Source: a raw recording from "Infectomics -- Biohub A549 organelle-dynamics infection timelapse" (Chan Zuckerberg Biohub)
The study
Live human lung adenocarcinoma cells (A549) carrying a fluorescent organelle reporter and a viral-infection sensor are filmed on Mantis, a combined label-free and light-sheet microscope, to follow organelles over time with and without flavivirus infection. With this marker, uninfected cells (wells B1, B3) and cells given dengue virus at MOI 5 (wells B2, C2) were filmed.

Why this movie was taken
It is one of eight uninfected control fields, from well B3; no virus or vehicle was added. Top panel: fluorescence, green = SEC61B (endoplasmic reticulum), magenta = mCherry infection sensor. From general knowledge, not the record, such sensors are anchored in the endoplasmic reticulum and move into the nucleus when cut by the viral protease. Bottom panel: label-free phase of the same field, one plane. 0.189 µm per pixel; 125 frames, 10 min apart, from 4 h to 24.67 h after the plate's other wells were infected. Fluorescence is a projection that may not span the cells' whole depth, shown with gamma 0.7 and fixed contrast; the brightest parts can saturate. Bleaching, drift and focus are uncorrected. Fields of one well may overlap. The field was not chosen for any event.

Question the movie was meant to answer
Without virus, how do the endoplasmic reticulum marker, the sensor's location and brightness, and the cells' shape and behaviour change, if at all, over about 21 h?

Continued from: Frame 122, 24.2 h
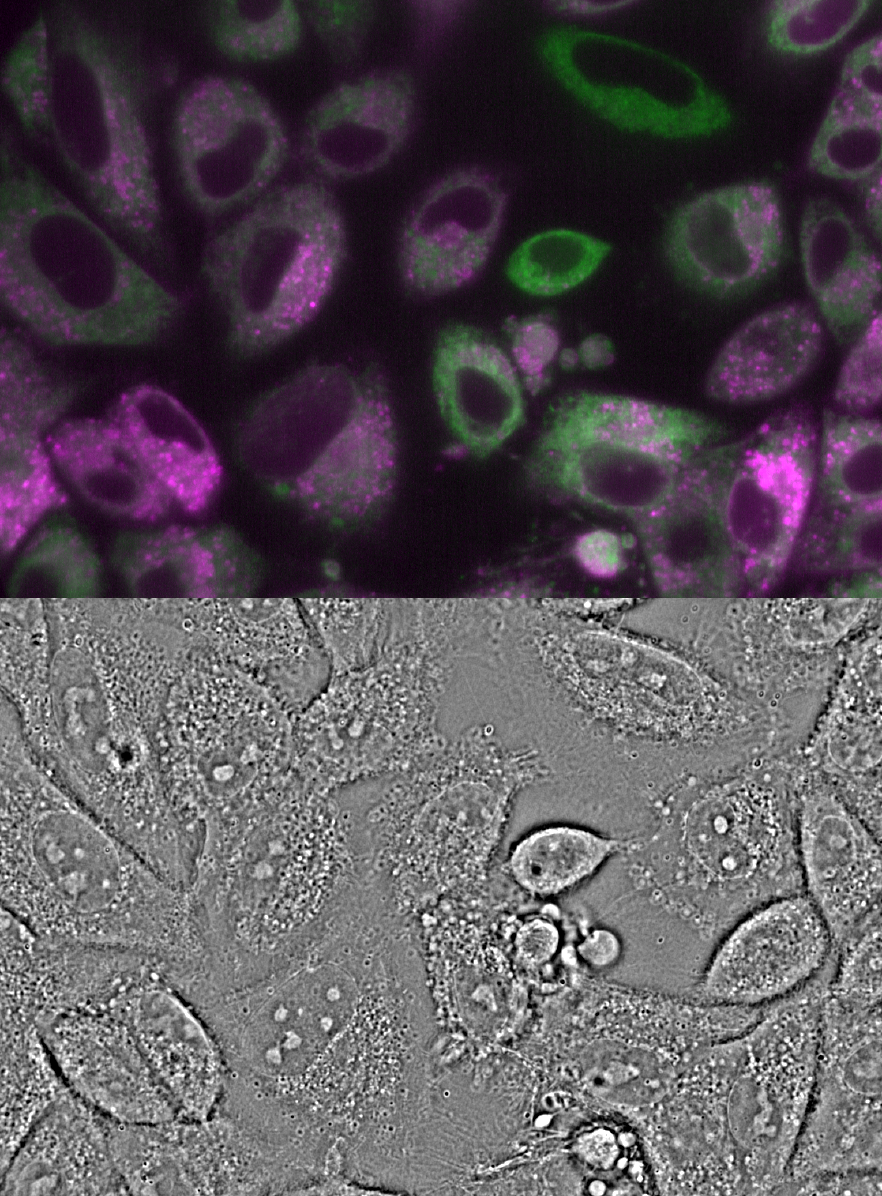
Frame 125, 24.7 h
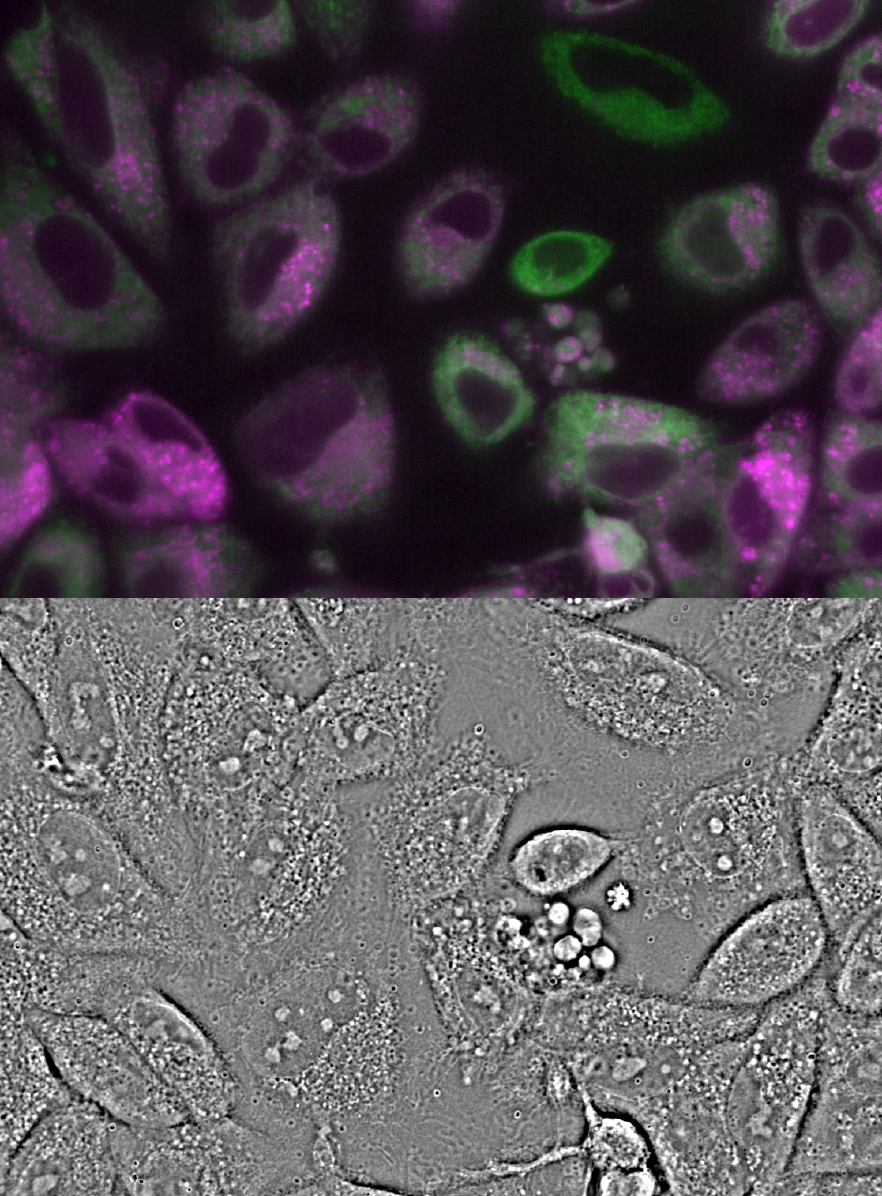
The dying cell beside the first daughters finishes breaking up. Its largest remnant divides into a cluster of small spheres by 24.5 h, each carrying SEC61B, sensor or both, and a small detached body lies alone on bare substrate. This matches apoptotic-body formation, in which contractile cortex pinches a dying cell into membrane-bound packets, though no caspase marker confirms it.

The compact body at the lower edge still looks like a dead remnant. It is filled evenly with SEC61B and sensor and shows no dark nucleus, unlike every spread neighbour. It stays round until 24.5 h, then by 24.7 h becomes angular with a short point. Thin sensor-bearing strands reach it across the bare substrate, apparently from a cell at the field's edge, and a cell with a dark nucleus now abuts it. Neighbours probably tug on it or begin to take it up, which these frames cannot decide.

Surviving neighbours keep dark, ER-rimmed nuclei and cytoplasmic sensor puncta. Over the film, uninfected cells thus divide, fold their nuclei, migrate and sometimes die without sustained nuclear sensor build-up, so a lasting nuclear signal would be more telling of infection than rounding, blebbing or brief haze.

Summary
These uninfected A549 cells keep cycling, crawling and reshaping their nuclei while the ER wraps each nucleus and the sensor stays mostly in cytoplasmic puncta. Six cells divide in view, splitting at about 4.3, 7.8, 9.5, 18.2, 19.8 and by 21.5 h; a seventh, at the field's edge near 21.2 h, is probable. Each rounds up, and in the best-resolved divisions SEC61B-marked ER surrounds a chromosome-like dark zone, then re-forms envelopes around dark nuclei as the daughters flatten. Sensor briefly gathers near new nuclei, then returns to the cytoplasm.

In interphase, nuclei notch, pinch and recover, probably under cytoskeletal force. A sensor-rich spindle cell migrates away from the first daughters between about 11 and 16 h. The monolayer is nearly closed at 4.0 h, but gaps have opened among its central cells by 16.2 h and widened by 24.7 h, when many cells are more compact and granular in phase. Two cells collapse in an apoptosis-like way: one blebs from 22.3 h and leaves a round remnant with no visible nucleus, and another blebs from 24.0 h and is a cluster of spheres by 24.7 h.

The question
The movie answers this partly. Location is clearest: no cell followed shows a sustained nuclear sensor build-up. In the brightest sensor cell, nuclear signal falls from about half to a third of the cytoplasmic level between 7.5 and 24.7 h, so nuclei are dim but not empty; haze shared by both markers fits overlap. By contrast, in an infected field of the same experiment many nuclei outshine their cytoplasm by 10.5 h and strongly by 17.2 h. SEC61B keeps its envelope-and-cytoplasm pattern, apart from division and death.

Brightness falls without virus. Across cell-covered area SEC61B drops by about 70% and sensor by nearly 40%. SEC61B falls about as much in a second field of this well and in another uninfected well, which makes bleaching the likeliest main cause, though turnover, dilution by division and focus are not separated. Sensor puncta do not clearly become fewer, and their share of the sensor signal is stable until late, falling only slightly by the end. Shape and behaviour clearly change through division, migration, nuclear folding, gap opening and late death. A single field cannot give rates or separate normal ageing from imaging stress.

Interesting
1. Nuclei fold and pinch reversibly. The first daughter's seam comes and goes, and the neighbouring two-lobed nucleus separates and rejoins before that cell dies at 24.0 h. I am fairly confident of folding, but a link to death is only a guess from one cell. Three-dimensional imaging with lamin and chromatin markers, plus actomyosin or microtubule inhibitors, would test the cause; an envelope-rupture reporter across many cells would test the link.

2. Sensor puncta differ from the ER marker's pattern and can be inherited unequally, roughly three to five to one at 18.2–18.8 h. They are absent from uninfected cells that appear to lack the sensor, so they are not autofluorescence. They may be lysosomes or autophagic bodies holding mCherry, which can be released from fusions and persist there (PMC3931630); confidence is high for the pattern, low for identity. LAMP1 co-labelling, blocked autophagy and counts of puncta per daughter would test this.

3. Gaps, compaction and granularity increase late, in cells without virus, and the same rise in phase granularity occurs in another uninfected well. I am confident of the change, but not of its cause, perhaps light or culture stress. Matched unilluminated, reporter-free and lower-dose controls with a caspase dye would separate these.

